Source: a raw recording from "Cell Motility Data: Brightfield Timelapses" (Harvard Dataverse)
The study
The authors embed human lung fibroblasts (CCL-151) in 3D light-crosslinked PEG-peptide hydrogels carrying the RGDS adhesion peptide, with 0 or 10 mM of a self-assembling collagen-mimetic peptide linker (CMP1a), and test how the matrix affects cell motility.

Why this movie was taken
It is one recording of a set with three gels per condition and two fields per gel, all imaged in one session; this is gel 3, field 2, with 10 mM CMP1a (half of the linker reactive groups). There is no fluorescent marker: grey is laser-scanned transmitted light (10x/0.3). There are 25 frames, 30 min apart, from 0 to 12 h (about 24 to 36 h after encapsulation), at 37 C and 5% CO2, with no recorded stimulus. The field is 639 µm wide (1.248 µm per pixel). It shows one fixed focal plane from a z-stack, so cells above or below it are blurred. Drift is uncorrected, with steps of up to about 35 µm; focus can drift and background brightness can change. Motion shared by all objects is gel or stage drift, not migration.

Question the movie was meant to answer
Do fibroblasts in the gel with collagen-mimetic peptide change shape or position over 12 h, and, compared with gels without it, does the peptide affect their motility?

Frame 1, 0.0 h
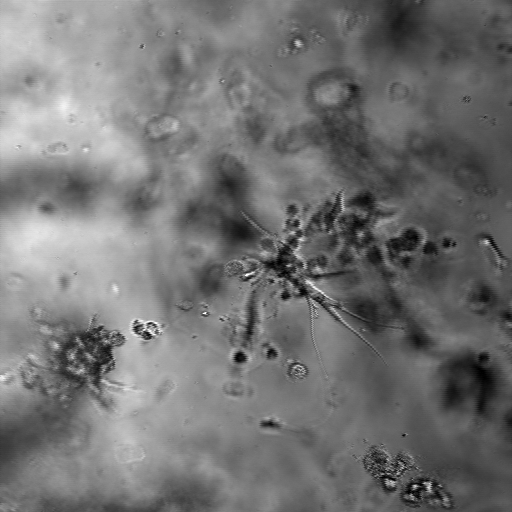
Human lung fibroblasts sit here inside a soft synthetic matrix, about a day after encapsulation. They grip it through integrins that bind the RGDS peptide on the PEG network. In other 3D gels, fibroblasts push out actin- and microtubule-supported protrusions, pull on these adhesions with actomyosin, and advance only if the mesh yields or is cut by proteases. Here half the linker reactive groups come from a collagen-mimetic peptide, whose triple helices probably assemble into fibril-like structures that could change stiffness, pore size or guidance. The experiment asks whether cells reshape or move in this matrix over 12 h. Comparison with peptide-free gels needs other movies.

The population is already mixed. Cells in a central cluster have spread radially, sending straight, tapering processes, some roughly 100–150 µm long, into the surrounding gel, so adhesion and matrix penetration began before filming. A second cluster shows shorter processes, while a small body below the centre trails a thin, curved process, perhaps a cell linked to the cluster. Many other cells remain rounded, and some grainy, lobed groups may be blebbing or dying, though without a viability marker this is a guess. Clustering probably reflects incomplete dispersal at encapsulation. Blurred cells lie outside the focal plane and cannot be staged reliably.

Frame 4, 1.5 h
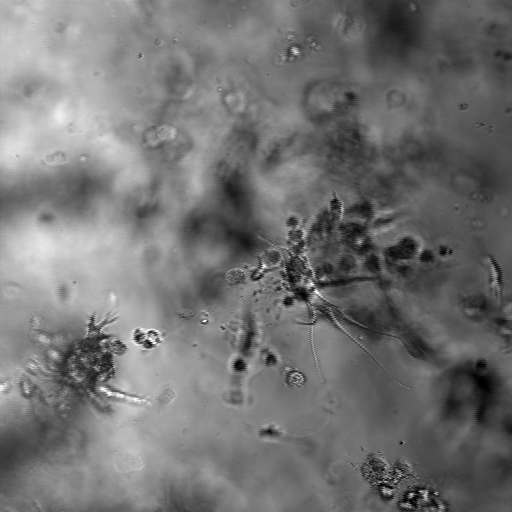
The fibroblasts are actively remodelling their protrusions in this gel, and the central cluster is doing so asymmetrically. Relative to stationary neighbours, which share a small gel or stage drift, its longest lower-right process has advanced roughly 35 µm and a darker process beside it about 30 µm. On the opposite side, the straight process has shortened by about 30 µm. Growth and shortening proceed gradually across the interval, and the cluster's core has shifted slightly toward the growing side. Extension probably reflects actin assembly and new integrin–RGDS adhesions, with actomyosin pulling in the opposite process, though tilt out of focus could contribute to the shortening.

The second cluster now sends several short fingers upward and its lower process is longer and more sharply defined. An isolated spindle-shaped cell near the edge has also lengthened and turned. The rounded cells and grainy groups move only with the gel, so motility is confined to a subset. Protrusion clearly outpaces any displacement of cell bodies so far.

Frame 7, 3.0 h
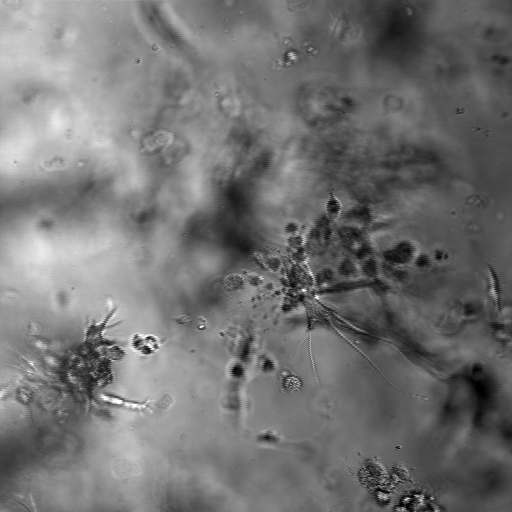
The central cluster keeps extending outward on the same side, so its polarity has persisted. After subtracting the shared gel drift, the longest process advances about 25–30 µm and the broader, darker one beside it about 35 µm, close to their earlier pace. The neighbouring downward process does not advance, but it puts out a fine side branch by 2.5–3 h. Sustained advance probably needs continual actin assembly and new RGDS adhesions at the tips, with the mesh yielding or being cut. The cluster core moves only with the gel, so this remains protrusion more than migration.

On the opposite flank, a short forked process withdraws and swings upward, which suggests weak or short-lived adhesion there. The second cluster's upward finger lengthens modestly.

A blurred, elongated cell or process enters at the upper edge from 2 h and progresses roughly 70 µm into the field, far more than drift; motile cells thus probably also lie outside the focal plane. Near the far edge, a blurred rounded body pushes a large lobe toward the central cluster by 3 h, perhaps a bleb or a second cell separating from it. Most other rounded and grainy cells remain passive.

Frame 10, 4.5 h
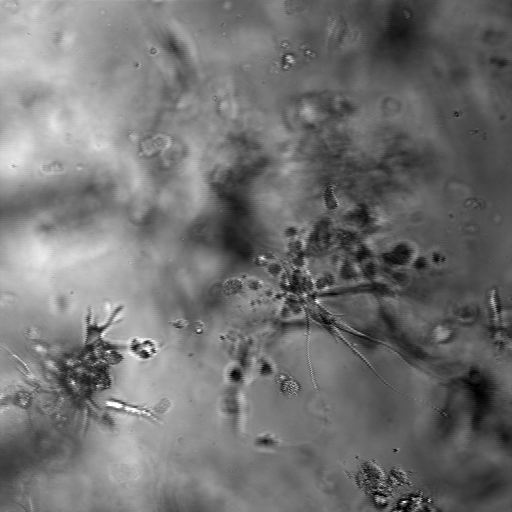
Some fibroblasts are now moving their bodies as well as extending processes. The blurred cell at the upper edge has advanced about 35 µm beyond gel drift, and its rear has entered the field, which supports whole-cell migration, although its outline is out of focus. The isolated spindle cell near the edge has shifted roughly 20–25 µm along its long axis. The small teardrop cell above the central cluster stretches and moves about 10 µm away from it.

The central cluster's longest process gains another 30 µm, so its polarity holds. The darker mass thickening the base of this bundle may be cell body or cytoplasm drawn forward by actomyosin. The downward process hardly changes length; its tip points at the thin curved process from the small body below, which has stayed in place since 0 h, so a link is possible but hidden by a defocused object between them. Its fine side branch disappears, suggesting a failed probe.

In the second cluster, the upward fingers splay. The bright lower "process" shifts outward at both ends, so it may instead be a separate cell leaving. The lobe near the far edge moves a further 10 µm or so from its rounded neighbour, which stays with the gel, so the lobe may be a separate cell. The grainy groups remain passive.

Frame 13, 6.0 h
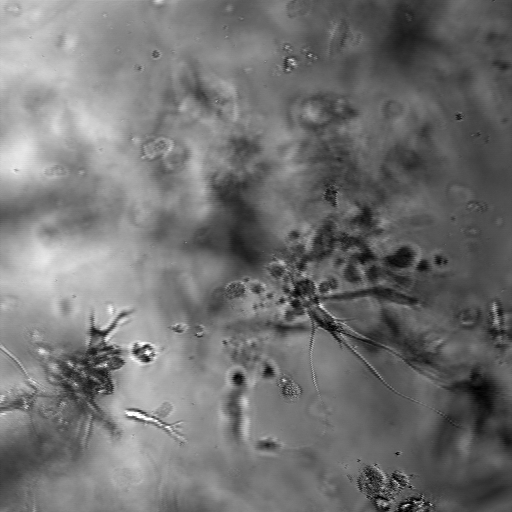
Single fibroblasts are now clearly migrating through the gel. The bright lower "process" of the second cluster is a separate, elongated cell, settling the earlier doubt: after subtracting drift, its rear moves about 20 µm outward and its front about 30 µm, passing a rounded neighbour that moves only with the gel. Its front splits into fine branches, probably testing several adhesion sites or gaps before committing. The blurred upper cell covers roughly 60 µm and begins to turn. A defocused, elongated cell below the central cluster also draws its rear past a stationary, dark rounded cell, so it appears to be travelling away from the cluster.

In the central cluster, the longest process gains only about 20 µm, slower than before, while the dark process beside the core advances about 30 µm and thickens along its length, so it may be another cell body leaving. The fine processes on the opposite flank have largely disappeared and the core looks more compact, consistent with rear detachment and contraction, although slight defocus could hide them. The downward process and small body below barely change. The teardrop cell stretches, then shortens by 6 h with little net progress; other rounded and grainy cells remain passive.

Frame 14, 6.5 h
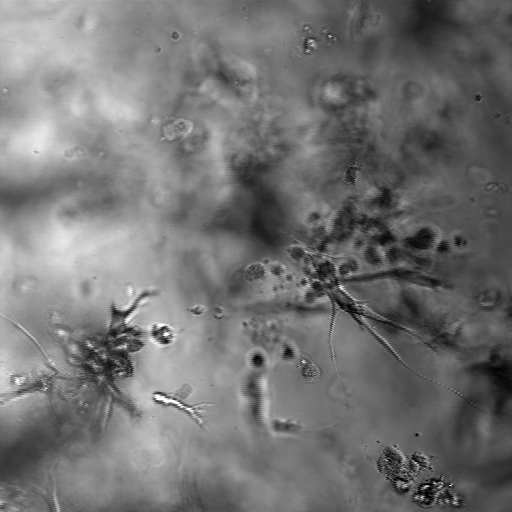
Fibroblast advance is uneven over this half hour: some cells push on while other protrusions stall. The whole gel shifts by roughly 35 µm, carrying rounded and grainy cells with it and taking the isolated spindle cell out of view, so only movement beyond that shift counts. In the central cluster, the dark process or cell beside the core advances another 10–15 µm, but the longest process makes no clear net gain, its first pause. This probably reflects an unfavourable balance of actin assembly, adhesion and mesh resistance at its tip. The neighbouring process fades distally, through retraction or defocus.

The escaped fibroblast draws its rear forward about 10 µm. One front branch lengthens about 15 µm while the other gains little, consistent with actomyosin pulling the body toward competing adhesions. In the second cluster, one upward finger shortens by about 10 µm and the other extends slightly.

Fine straight processes are visible again on the central cluster's opposite flank, so my earlier reading of rear detachment is weakened; defocus probably hid at least some of them.

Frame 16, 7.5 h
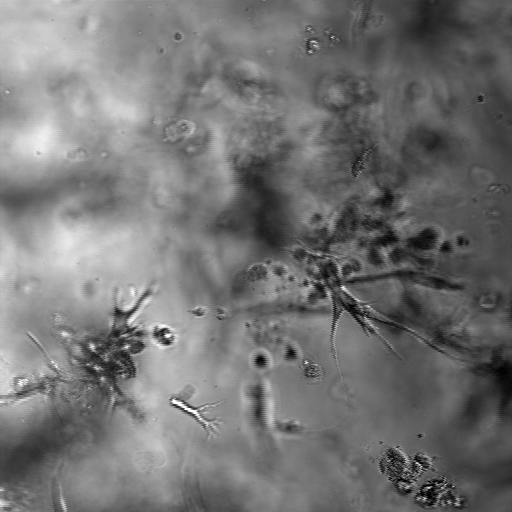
The fibroblasts now show that established protrusions can fail much faster than they grow. The central cluster's longest process, stalled in the last note, remains extended until 7 h and then loses about 110 µm by 7.5 h, leaving a shorter, sharp-tipped process along its old path. A long process left of the second cluster also loses at least 35 µm from its far end in that half hour. Adhesion failure followed by actomyosin recoil is the likely cause; defocus could contribute, but nearby structures remain sharp.

The cluster still favours the same side: the dark process gains about 15–20 µm. The neighbouring process, faint distally before, is visible again along its old path to about where it ended at 6 h, so this is probably recovery from a brief retraction or defocus more than new growth.

The escaped fibroblast's rear moves about 20 µm, mostly after 7 h, while its front advances 10–15 µm and splits into a tuft. The blurred upper cell has turned sideways and travels about 25 µm. The teardrop cell elongates and moves roughly 15 µm away, this time bringing its rear along. Most rounded and grainy cells remain passive.

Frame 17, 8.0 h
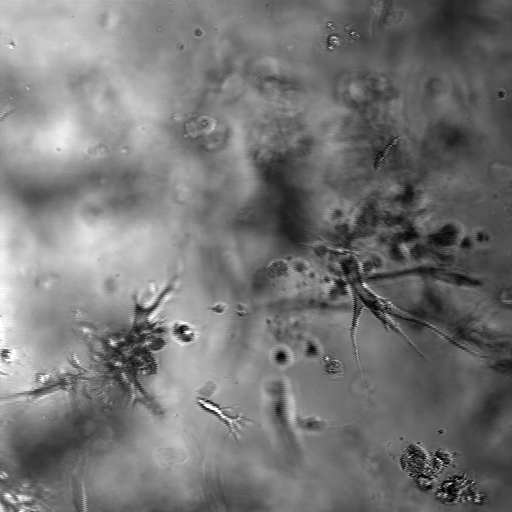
The fibroblasts keep reshaping this half hour, but mostly in small steps, and one earlier failure runs to completion. The long, thin process on the second cluster's flank, which began to withdraw by 7.5 h, shrinks from nearly 60 µm to a short stub while its surroundings stay sharp, so retraction after loss of adhesion is more likely than defocus. On the other side, an upward finger gains perhaps 10–20 µm, though its tip is faint.

The escaped fibroblast moves its rear and front together by roughly 10 µm beyond the shared gel drift of about 25 µm. Its long upper branch folds into a tighter tuft, consistent with losing or reorienting an adhesion as the body advances.

In the central cluster, the dark process stalls, while a sharp-tipped lower process gains about 10 µm. The thin, curved strand now reads almost continuously from the small body to the downward process, supporting physical contact. The teardrop cell slims, its front advancing slightly more than its rear. Rounded and grainy cells show no motion of their own.

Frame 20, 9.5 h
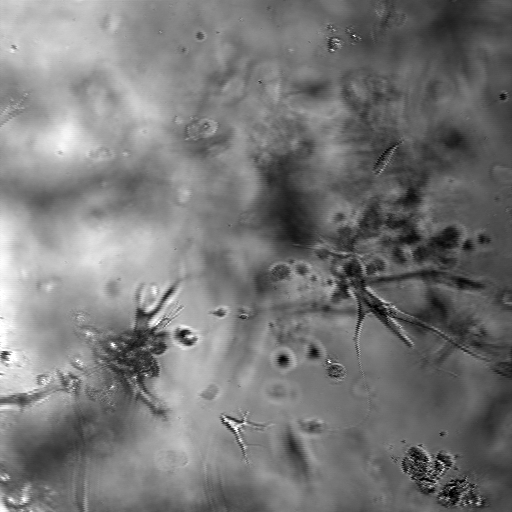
Fibroblasts are probing in several directions while a few move their bodies. The escaped fibroblast carries its rear about 30 µm beyond gel drift, mostly after 8.5 h, and opens its tuft into a Y with two diverging arms and small spikes. This fits actomyosin pulling the body forward while competing adhesions leave its direction unsettled. Beyond it, the defocused elongated cell travels roughly 45 µm, uncovering a stationary rounded neighbour, and the blurred upper cell moves about 40 µm sideways toward a blurred, ring-shaped body.

In the central cluster, the sharp-tipped lower process creeps outward and thins to a fine strand distally by 9 h. By 9.5 h its thicker part ends bluntly nearly 60 µm short of the earlier tip, but the outer strand stays in place. Cytoplasm has probably drawn back from the tip, leaving a retraction fibre; full recoil is not shown, and defocused processes now crossing here may hide the middle. A fine process on the opposite flank gains about 10 µm.

The second cluster sends out a new fan of straight fingers, clear by 8.5 h and lengthening afterward, so protrusions are still being initiated. The teardrop cell briefly swings toward the central cluster, then back, without net progress. Rounded and grainy cells remain passive.

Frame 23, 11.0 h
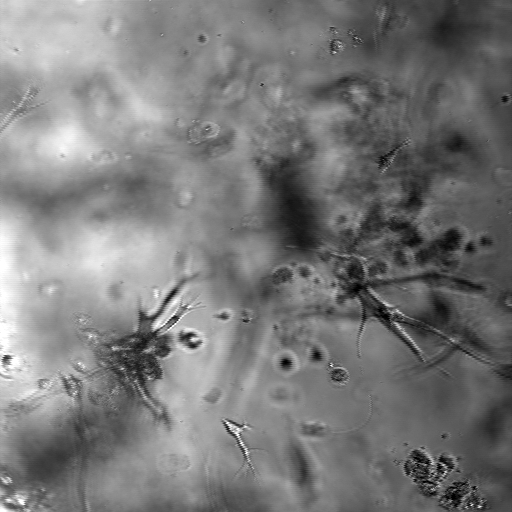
The fibroblasts are breaking contacts and redistributing between protrusions. By 10 h the central cluster's downward process has shrunk away from the thin curved strand, leaving a gap of about 40 µm. The strand keeps its curve, so it is probably anchored along the matrix rather than held taut by the cluster; the contact I inferred was temporary or only apparent.

The escaped fibroblast extends its side arm to, or nearly to, the small body by 10.5 h, then loses most of it by 11 h. Its other arm gains about 15 µm and branches at the tip, while the body stays put. This resolves its competing directions, probably through adhesion failure and contraction.

The second cluster's new fan advances about 20 µm and its thick base shifts outward, perhaps another cell leaving. To its left, a thick dark portion slides out of view, leaving a pale track; migration is likelier than a retracting process, though defocus could contribute. At the upper left edge, another cell's branched front advances about 30 µm into the field beyond drift, and the blurred upper cell reaches the ring-shaped body by 11 h. The cluster's sharp-tipped process regrows about 20 µm, beneath a defocused fan of processes that lengthens across it. Rounded cells remain passive.

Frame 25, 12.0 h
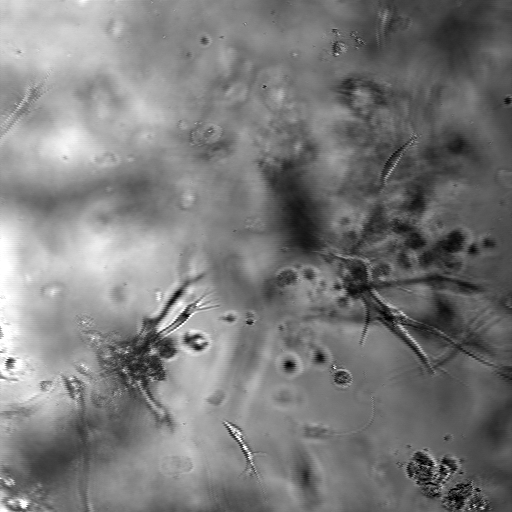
The fibroblasts end the recording still remodelling, with single cells settling into simpler polarity. The escaped fibroblast withdraws the rest of its side arm by 11.5 h and becomes a spindle; its body barely moves, and only a faint strand extends beyond its branched front. Probably one set of adhesions now carries most of its actomyosin tension. The teardrop cell lengthens from about 50 to 75 µm, mostly toward the central cluster, so it is spreading at both ends more than travelling.

The second cluster's fan gains about 15 µm beyond drift and its thick base again moves outward, supporting a cell leaving, while a nearby spike retracts. In the central cluster, the sharp-tipped process advances about 15 µm as the downward one shortens by nearly 20 µm. A fine process on the opposite flank loses its distal part, through retraction or defocus.

Rounded cells remain passive. Over 12 h, a subset clearly reshaped and a few cells migrated; whether the peptide affected this needs the peptide-free gels.

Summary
In this gel, fibroblasts move by extending processes that probably grip RGDS through integrins, then drawing the body forward with actomyosin; dermal fibroblasts in similar PEG gels elongate, attach, move the body and release the rear (PMC3857815). Only a subset did so. The central cluster already had long processes at 0 h and kept extending mainly on one side, its longest process advancing nearly 100 µm beyond gel drift by 4.5 h. That process stalled by 6.5 h and lost about 110 µm between 7 and 7.5 h, while neighbouring processes persisted. The second cluster released an elongated cell, recognisable as separate by 6 h. Its rear travelled roughly 90 µm beyond drift from 4.5 to 9.5 h while its front branched. It then stopped, still branched and extending a side arm, before losing that arm and becoming a spindle by 11.5–12 h. Two defocused cells travelled farther: one entered at the upper edge at 2 h, turned, and reached a ring-shaped body by 11 h, roughly 150 µm or more along its path; another appears to have moved about 175 µm away from the central cluster over the recording. The teardrop cell moved about 40 µm from 4.5 to 12 h and elongated. A new fan of processes left the second cluster from about 8.5 h. Most rounded and grainy cells moved only with the gel.

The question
This movie answers it partly. Some fibroblasts clearly change shape and position in the peptide-containing gel. Protrusive growth shows between 0 and 4.5 h, retraction between 6.5 and 9.5 h, and body migration in the escaped fibroblast between 4.5 and 9.5 h, with defocused cells travelling through most of the recording and rounded neighbours marking drift. Many cells neither protrude nor travel. One focal plane, blur and clustering prevent a reliable motile fraction or 3D speed, and the gel also rotates slightly, so displacements are good to about 10 µm over 12 h. Two peptide-free fields from the same set also contain a few cells extending processes among many that stay rounded, so these behaviours do not require the peptide. Whether it affects motility cannot be answered here: that needs drift-corrected tracking of all peptide and peptide-free fields, with each gel as the replicate.

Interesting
First, the central cluster's longest process grew at roughly 0.35 µm/min but retracted at nearly 4 µm/min or more. This could mean gradual assembly followed by sudden adhesion or matrix-anchor failure. I am fairly confident of the asymmetry, less of the cause. Faster 3D imaging of actin and paxillin, with and without blebbistatin, would test it.

Second, by 12 h the blunt front of a process from the same bundle had advanced about 35 µm from 9.5 h, apparently along the lost process's path, where a faint strand remained. Residual fibres or a softened, cleaved channel might guide it. Confidence is moderate to low. Membrane labelling, fluorescent gel and protease inhibition would test this.

Third, the escaped fibroblast travelled while branched, stopped about 1.5 h before it lost its side arm, and withdrew that arm soon after nearly touching the small body. Contact repulsion or tension balance could explain the withdrawal, but not the earlier stop. The sequence is clear, but it is one cell. Many tracked encounters and traction measurements in 3D would separate these possibilities.

